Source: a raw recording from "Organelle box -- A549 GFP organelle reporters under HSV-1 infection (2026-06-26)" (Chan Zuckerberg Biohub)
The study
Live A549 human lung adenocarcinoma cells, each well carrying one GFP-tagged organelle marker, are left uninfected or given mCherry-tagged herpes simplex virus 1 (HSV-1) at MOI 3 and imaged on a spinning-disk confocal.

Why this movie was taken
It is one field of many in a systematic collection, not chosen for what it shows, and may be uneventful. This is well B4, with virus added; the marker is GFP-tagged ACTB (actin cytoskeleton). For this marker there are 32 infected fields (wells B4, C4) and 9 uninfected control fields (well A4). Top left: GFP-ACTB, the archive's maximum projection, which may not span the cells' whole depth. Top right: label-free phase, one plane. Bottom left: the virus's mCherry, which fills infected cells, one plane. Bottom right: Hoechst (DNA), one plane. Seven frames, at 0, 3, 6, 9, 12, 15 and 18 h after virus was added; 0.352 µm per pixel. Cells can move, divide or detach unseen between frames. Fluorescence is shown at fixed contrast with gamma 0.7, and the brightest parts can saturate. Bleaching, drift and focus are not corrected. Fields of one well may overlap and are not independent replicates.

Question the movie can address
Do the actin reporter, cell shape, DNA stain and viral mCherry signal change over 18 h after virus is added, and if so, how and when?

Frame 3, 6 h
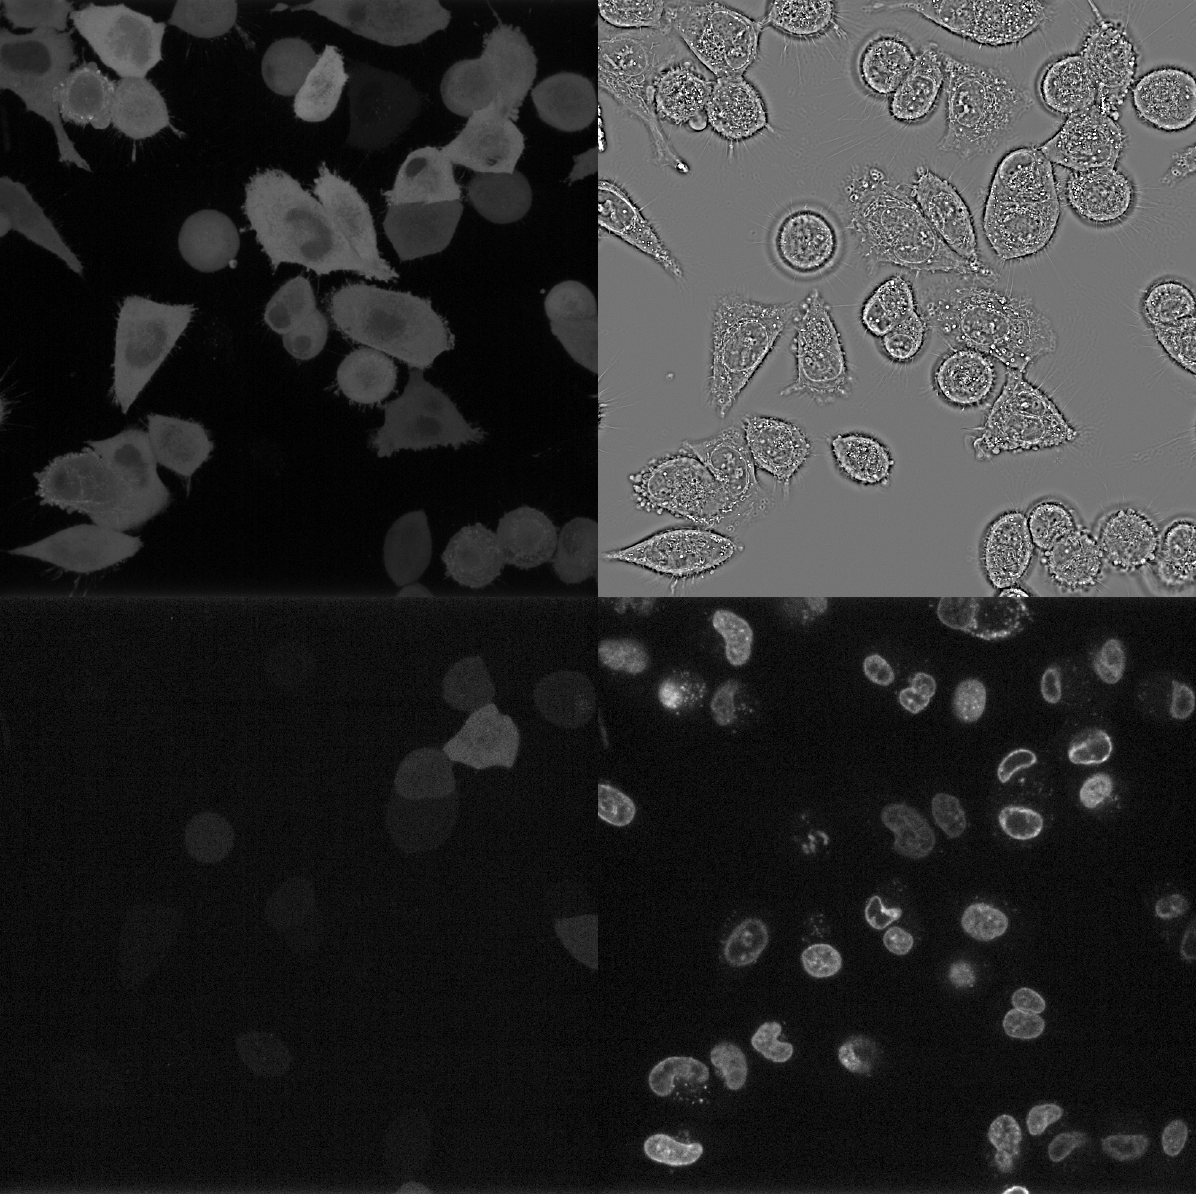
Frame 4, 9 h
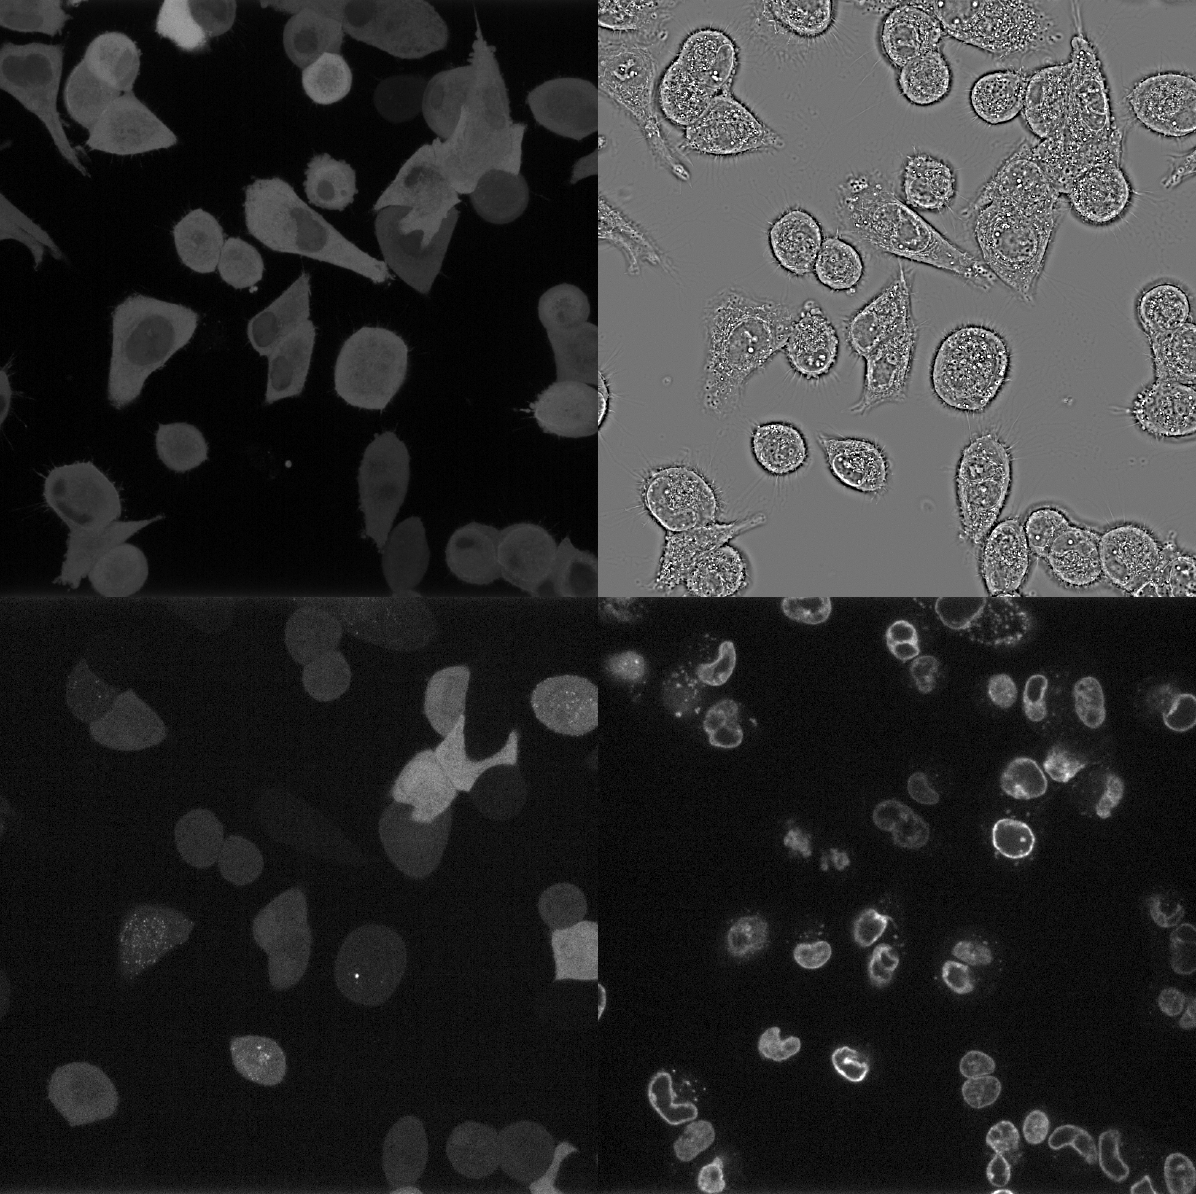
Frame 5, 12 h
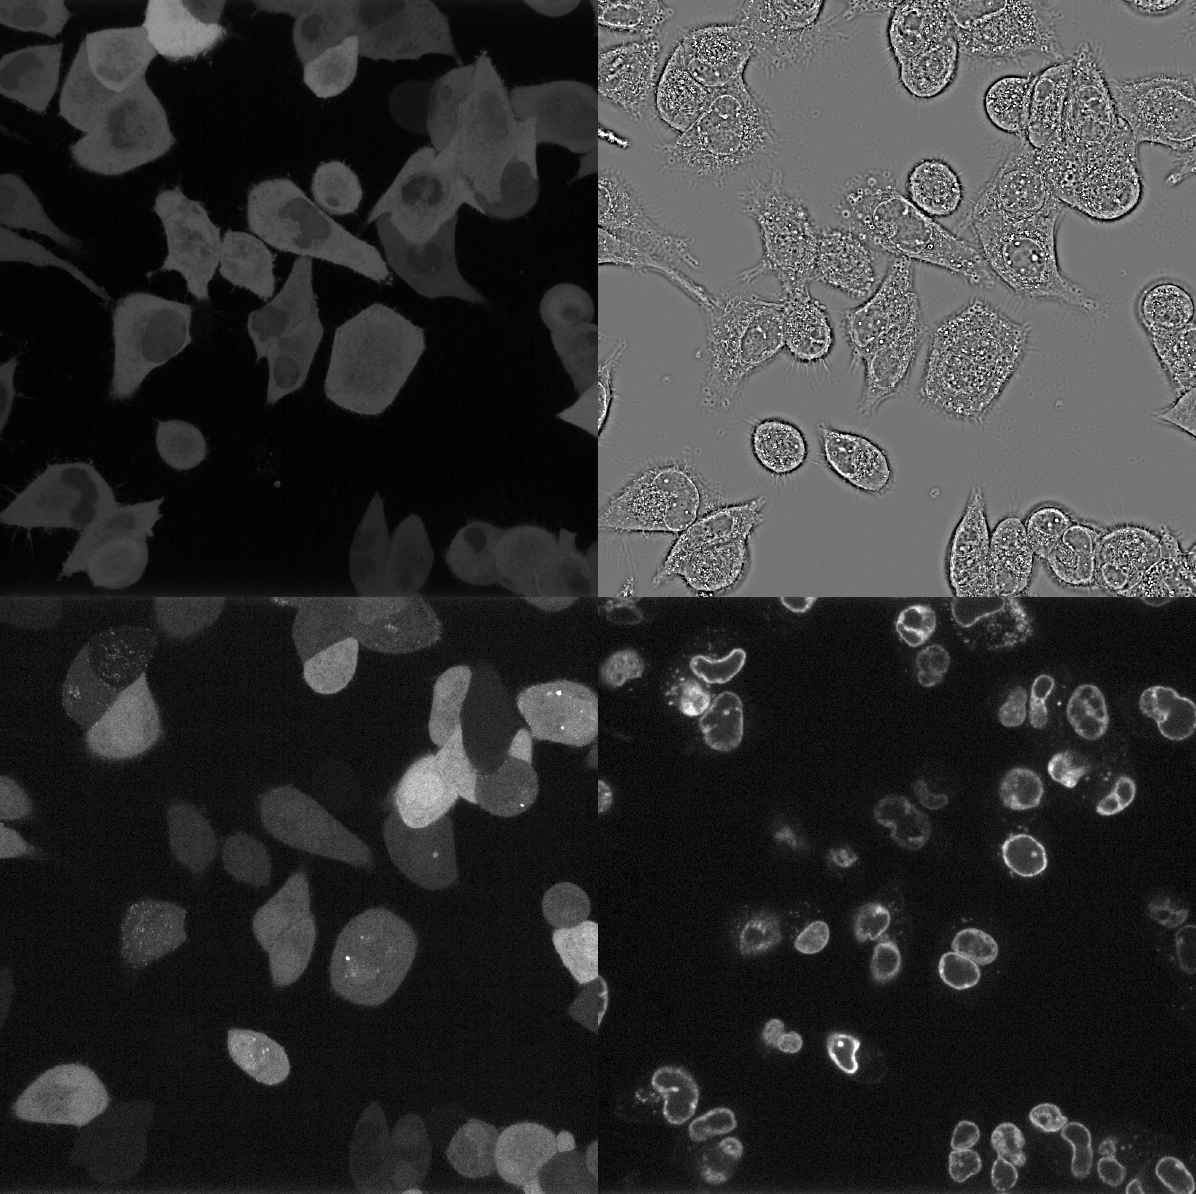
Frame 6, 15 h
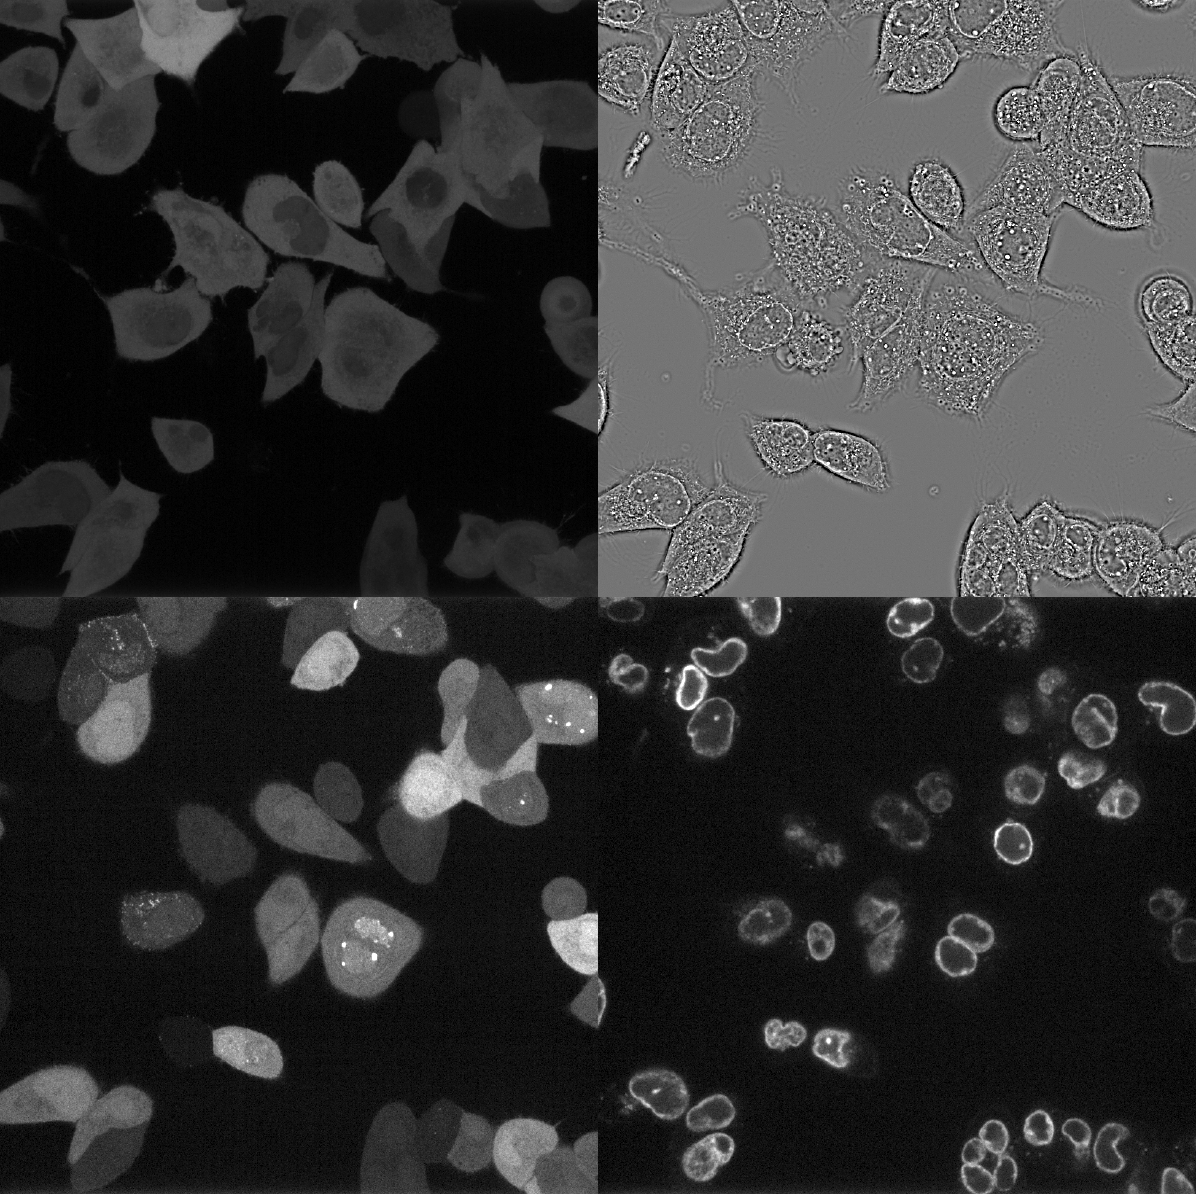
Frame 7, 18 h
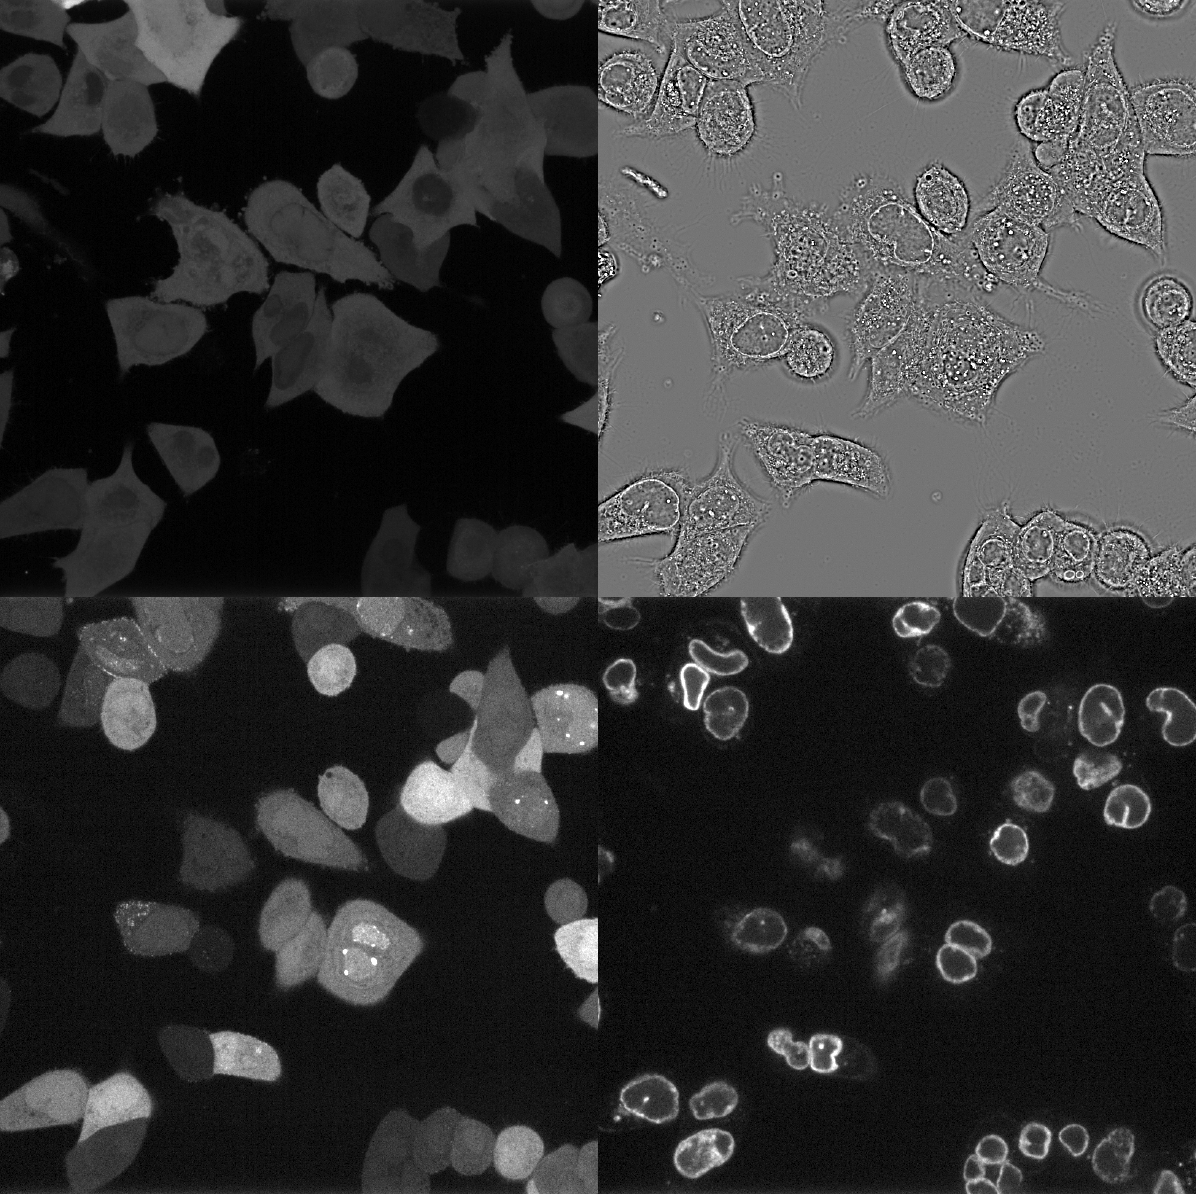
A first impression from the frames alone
Two nuclei in one cytoplasm hold differently organised mCherry assemblies. Seen: the cell has one bright mCherry punctum at 9 h and a few specks at 12 h. At 15 h it has a clustered granular mass and, apart from it, several compact bright foci, and both patterns persist at 18 h. The mass and the foci appear to lie over different Hoechst-hollow nuclei, although registration between panels was judged only by eye. Established: HSV-1 nuclei form replication compartments and, later, capsid-associated assemblies, but the fusion partner of this mCherry is not stated. Inference: if both nuclei receive the same cytoplasmic pool of viral protein, the difference in assembly form is set within each nucleus, for example by genome number or replication stage. The binucleate cell would then be a natural internal control that the notes did not use.

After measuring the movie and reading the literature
Two nuclei in one infected cell behave differently
In one herpes-infected cell with two touching nuclei, the red viral label forms a few bright dots at the edge of one nucleus and a grainy mass in the other, and the nuclei hollow out about one frame (3 h) apart, possibly because two separately infected cells had just fused.

What cannot be tested comes first: mCherry and Hoechst are single planes, frames are 3 h apart, the mCherry construct is unknown, and there is no membrane or genome label. The pattern is therefore seen; its cause is not.

In one cell, the two nuclei hold differently organised viral mCherry. Overlay on Hoechst places both structures inside nuclear rims. At 18 h the lower nucleus has three peripheral foci covering 8.6% of its area; the upper has a grainy mass covering 35.5%, with nucleoplasm at 1.86 times the cytoplasm against 1.49. The 15 h values are nearly the same, and a second segmentation agrees in direction. The control field has no nuclear spots in seven frames.

The nuclei also look out of step: the lower is hollowing at 9 h while the upper is still filled; at 12 h the upper is partly hollow, at 15 h both are. The upper was less sharp at 9 h, so part of this lag may be focus. Sampling one plane could also exaggerate the late contrast, though both rims are sharp then. The gamma display and clipping could not produce it. GFP, a projection, could hide a seam between overlapping cells; the single-plane mCherry shows none either.

One cytoplasm is likely from 9 h. Its halves agree in mCherry within about 7% at four of four times by two methods; 11 of 190 other neighbouring pair-frames agree as closely. Against this, two GFP-distinct cells elsewhere also matched at 18 h.

The history changes the reading. At 6 h there were two bodies, one flat and one rounded, with a gap along most of their interface; at 9 h one binucleate cell. Fusion is the simplest account. Against it, no clear seam is visible at 0-3 h and the 6 h contact might be a bridge. If fusion occurred, different infection histories could explain the discordance, and the proposed internal control starts only at about 9 h.

The exact pattern occurs in one of three binucleate-looking cells examined: another differs mildly in level without foci, the third is nearly concordant. It is in none of three other infected movies; an automatic search added no usable cell.

No paper accompanies the data. The nearest paper opened, PMC6546242, describes unequal replication compartments within a cell; tagged VP26 can aggregate in nuclei (PMC3432071). What remains new is a two-nuclei comparison in one cell. It is a lead for z-stacks and faster imaging of fused pairs with unequal GFP.

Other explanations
1. One binucleate cell throughout, pinched at 6 h, with a nucleus-intrinsic difference (about 20%). For: no clear seam at 0-3 h, narrow contact at 6 h. Against: gap round most of the 6 h interface; very different shapes of the two bodies.
2. Two apposed cells that never fused (about 12%). For: B4_10 cells distinct in GFP reached 300 v 296 in mCherry at 18 h; chance agreement occurs in 11 of 190 pair-frames. Against: agreement at four times, no seam, a perinuclear ring in phase and mCherry round both nuclei.
3. One kind of pattern cut at different heights in the single mCherry plane (about 13%). For: one plane only; upper rim less sharp at all times and clearly so at 9 h. Against: both rims sharp at 15-18 h; nucleoplasmic level as well as shape differs in both frames.
4. Tag-driven aggregation (nature of the foci; compatible with all above), unresolvable because the construct is not stated.
5. Panel misregistration, clipping, bleed-through: rejected. Structures fit inside rims over several frames; clipping cannot create a mass in one nucleus and foci in the other; control has no spots.

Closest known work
Nearest opened: PMC6546242 (passages): replication compartments within a cell differ in size and shape, few genomes start them, viral proteins may spread among compartments in one nucleus. Same: heterogeneous nuclear assemblies. Left as new: a comparison of two nuclei in one cytoplasm, in one cell only.
PMC5161387 (passages): mCherry level per cell follows number of genomes starting infection; between cells, CMV-promoter reporter, nothing on binucleate cells in passages returned.
PMC3432071 (passages): fluorescent-tagged VP26 can aggregate in nuclei depending on tag, cell type and progression; resembles the foci, but the tag here is unknown.
PMC6832731 (passages): compartment growth and chromatin marginalisation are concurrent; same hollowing, no binucleate comparison in passages read.
PMC7948757 (passages): four infection stages, high cell-to-cell variation; not nucleus by nucleus.
PMC5671993 (not opened; abstract): onset varies by more than 3 h between cells.
Searches in checks found no direct match in the literature reached.

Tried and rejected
First segmentation leaked round the lower nucleus; replaced in a check. GFP-mask areas and sums merged neighbours. One C4_6 cytoplasm point fell outside the cell at 18 h, and point samples in the main left pair and C4_10 pair 2 drifted off target; not used. Equality 'within 2% at four times' was withdrawn after a second ring gave 5.6% and 6.7% at 9 and 12 h. The automatic binucleate search found no further usable cell and missed the two by-eye ones. GFP mixing cannot test fusion because both bodies matched.

